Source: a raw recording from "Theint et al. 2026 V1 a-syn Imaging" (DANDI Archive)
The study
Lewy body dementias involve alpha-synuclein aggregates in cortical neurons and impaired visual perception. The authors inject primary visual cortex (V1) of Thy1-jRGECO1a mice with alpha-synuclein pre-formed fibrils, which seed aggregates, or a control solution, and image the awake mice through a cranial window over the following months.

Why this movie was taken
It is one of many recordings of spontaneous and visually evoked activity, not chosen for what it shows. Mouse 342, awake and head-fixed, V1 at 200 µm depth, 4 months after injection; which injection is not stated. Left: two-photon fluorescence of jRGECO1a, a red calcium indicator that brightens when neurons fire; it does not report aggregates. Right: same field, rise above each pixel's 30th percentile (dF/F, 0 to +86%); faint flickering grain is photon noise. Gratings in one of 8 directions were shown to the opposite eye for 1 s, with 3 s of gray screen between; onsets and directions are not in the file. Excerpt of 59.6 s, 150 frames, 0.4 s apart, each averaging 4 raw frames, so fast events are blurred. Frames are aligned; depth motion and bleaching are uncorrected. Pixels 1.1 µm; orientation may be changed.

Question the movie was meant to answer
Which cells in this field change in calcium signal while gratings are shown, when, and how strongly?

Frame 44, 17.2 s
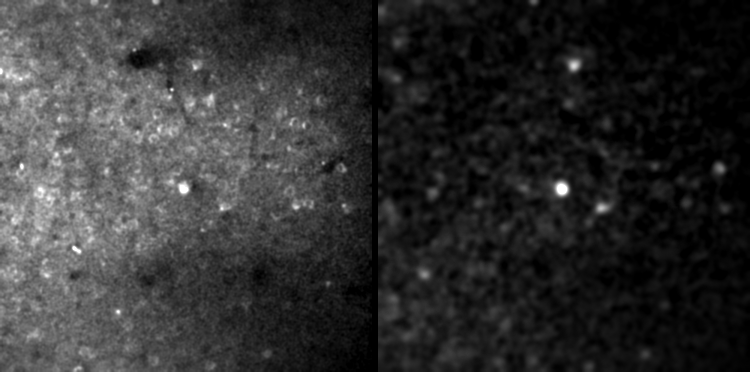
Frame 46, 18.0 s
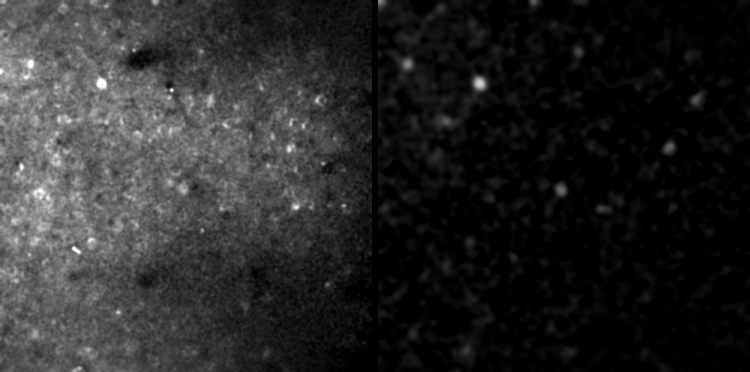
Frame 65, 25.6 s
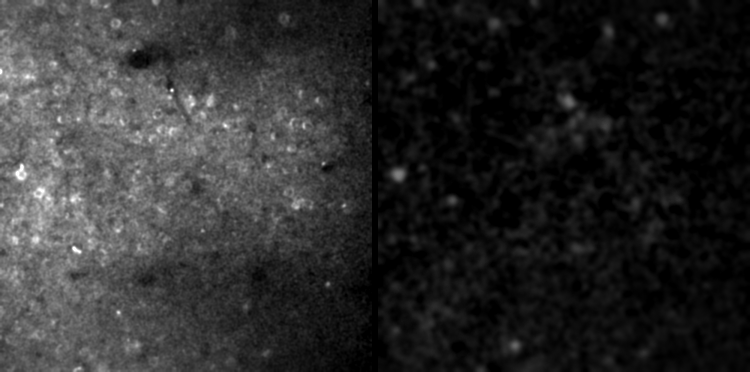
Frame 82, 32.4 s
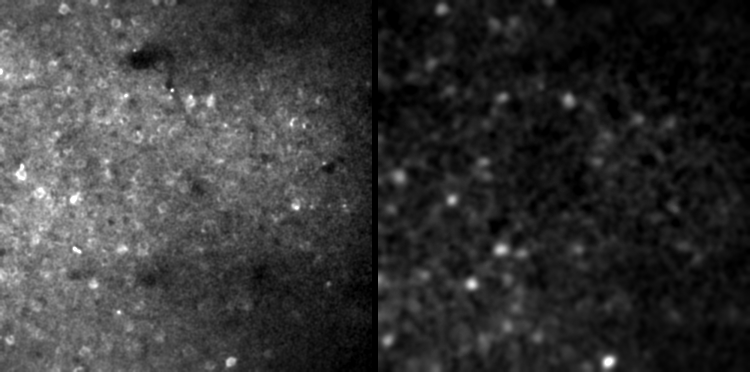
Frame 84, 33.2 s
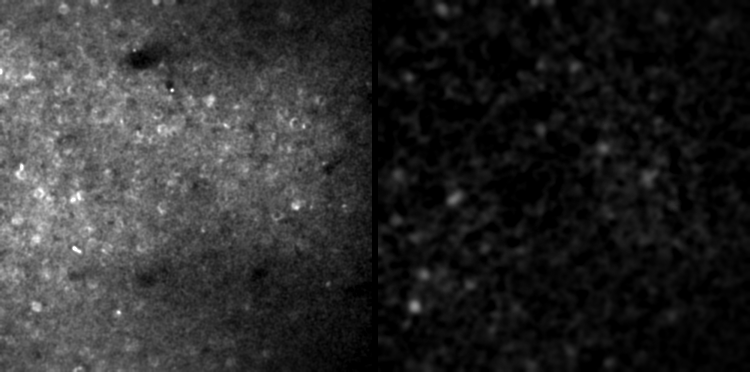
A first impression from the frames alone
The central pair tends to switch on 1.2 to 1.6 s after the field drop, as an offset response might. Seen in sheets and notes: one or both of the pair rise, weakly or strongly, at about 11.2-11.6, 15.2, 19.2-19.6, 23.6, 27.2-27.6, 43.6, 47.6, 51.2 and 59.2 s. Each is 1.2-1.6 s after a drop or predicted drop, in about nine of 15 cycles. Four of those cycles (starting 10, 14, 18 and 26 s) have 32 s partners that also show it (42, 46, 50 and 58 s). The cycles starting at 2 and 6 s, and their partners at 34 and 38 s, show no such rise in the sampled frames. Other bursts (0.0, 17.2 and 52.4 s) come later in the cycle. Inference: if the drop follows grating onset, gratings lasting 1 s would end just before these rises, so the pair may respond to the return of gray after several directions. V1 offset responses are known from other work. If onset is instead about 1 s after the drop, these are ordinary onset responses. Either result would fix the timing of the stimulus.

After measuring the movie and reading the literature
Two neighbouring neurons tend to fire after gratings
In one recording from awake mouse visual cortex, two neighbouring neurons stay quiet during an inferred one-second striped pattern and each lights up at about its end in 9 of 15 presentations.

The decisive tests, aligning the cells to logged grating times or varying grating duration, cannot be run: the file holds no stimulus log and the raw frames are unavailable. Timing below is inferred from the movie.

What is seen. The field follows a 4.0 s cycle, the protocol's trial length. Two adjacent cells are near baseline for 1.2 s after the reader's brightness drop, then rise in the next two frames. Each does so in 9 of 15 cycles, one or both in 11. Both lock to the cycle (p=0.010 and 0.00025, a check, uncorrected for choosing the pair). The count hardly depends on neuropil correction and is similar in both halves. Motion and averaging do not explain it, and the cells are separate bodies. The reader missed B's rises at 6 and, weakly, 38 s.

Why the end of the grating. Population patterns repeat after 32 s, eight trials, chiefly in the 0.8 s beginning 0.4 s after the drop (r 0.09 and 0.15, p=0.0005 each), and only weakly when the pair rises (0.02). A fixed sequence of eight directions would do this. Five cells chosen on the first eight cycles as active in the interval are active there again in the other seven, while 30 of 177 fall at its start. Three of four other grating movies show a clear 32 s repeat in the window where most cells respond; the fourth is poorly defined. So the interval is probably the 1 s grating. Frames of 0.4 s leave room for a response to its last moments, and 1-2 of 15 rises start one frame earlier.

What counts against a strong claim. The pair is not special: 9 and 14 of 177 ROIs rise in these bins. Neither cell is confined to the phase: A is active in gray in 11 of 14 cycles, B in 7-9. Release from suppression therefore fits A as well as an offset response does; B's average is more transient. Direction dependence is insecure. B's amplitude repeats at 32 s (r=0.85, p=0.008, seven pairs), but 9 of 177 ROIs do as well; A's does not reach significance. A post-grating rise is clear in none of the four other grating movies, with one ambiguous.

Offset and grating-suppressed cells in V1 are established. The nearest paper opened, PMC4537103, reports late stimulus-selective reactivation after grating flashes in awake mouse V1. The source paper could not be read. The injection is unstated, so nothing bears on alpha-synuclein. The value is practical: stimulus timing can largely be recovered from this movie, and an analysis limited to the grating second would miss these cells.

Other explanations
1. Onset response, grating starting at bin 8 (about 0.1). For: in the other grating movies most locked cells rise during the tuned window. Against: here the tuned window is bins 6-7, with only 0.02 in bin 8.
2. Late part of the grating response, such as a late drift phase (about 0.15, overlapping the timing error). For: bin 8 may include the grating's last moments; 1-2 of 15 rises start in bin 7. Against: bins 5-7 otherwise silent; B and A continue up into bin 9; Thy1-jRGECO1a half-decay 110-180 ms does not explain the delay.
3. Release from suppression with spontaneous gray firing: included in the best explanation; preferred for A (11 of 14 cycles active in gray). B's mean decays through gray, which favours a transient offset response, but 7-9 of 14 cycles stay active.
4. Motion, neuropil or brightness artefact (<0.03): checks.
5. Chance choice of bursty cells (<0.05 for phase locking; not excluded for B's 32 s repeat, reached by 9 of 177 ROIs).

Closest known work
Nearest: PMC4537103 (opened at matching passages). Awake mouse V1; a grating flash gives an early response and a late, stimulus-selective reactivation lasting about 2 s, also seen by two-photon imaging. Same: activity after a grating has gone. Differs: its cells also fire early; flashes rather than 1 s drifting gratings. What is left as new here: only another instance, in an injected jRGECO1a mouse, of cells silent during the grating.
PMC6181368 (opened at passages): Thy1-jRGECO1a in V1; used for decay time.
PMC7092962 (opened at passages): V1 depth survey; no offset analysis in passages found.
PMC7237886 (opened at passages): gratings separated by gray; no offset passage found.
PMC8643497 (opened at passages): alpha-synuclein and cortical imaging, no grating responses found.
PMC2441438 (abstract only): OFF responses after brief stimuli in ferret areas 17 and 18.
PMC10409754 (abstract only): edges of gratings in superior colliculus; not offset in time.
Offset and stimulus-suppressed cells in V1 are established knowledge; no paper opened was a direct test of this.

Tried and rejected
- Predicting stimulus phase in other movies from a fixed raw-frame clock failed.
- Deciding whether the drop is screen light, gain or neuropil: not conclusive (relative drop 4-7% across brightness classes; mostly smaller in static spots).
- Rises in bins 5-7 could be made by subtracting a falling surround; unsubtracted traces still show them in several cells.
- A population-wide tuned offset response: lag-8 r of off-rise cells is weak (median 0.15, against 0.16 for all cells), so rejected.
- Direction tuning of the pair as a firm claim: withdrawn, since 9 of 177 ROIs match B's repeat, and single-bin repeats are lower (A 0.2-0.4, B 0.6-0.8).
- First motion check failed on an argument; rerun.
- Raw-data handling: averaging four frames cannot make a 4 s lock but limits timing to 0.4 s; smoothing (1 px) is far below the 13 px separation of the cells. The 59.6 s excerpt (600 of 1500 raw frames) limits partners to seven. One optical plane, no projection. Uncorrected depth motion remains; image similarity is nearly flat with phase (0.841-0.866).

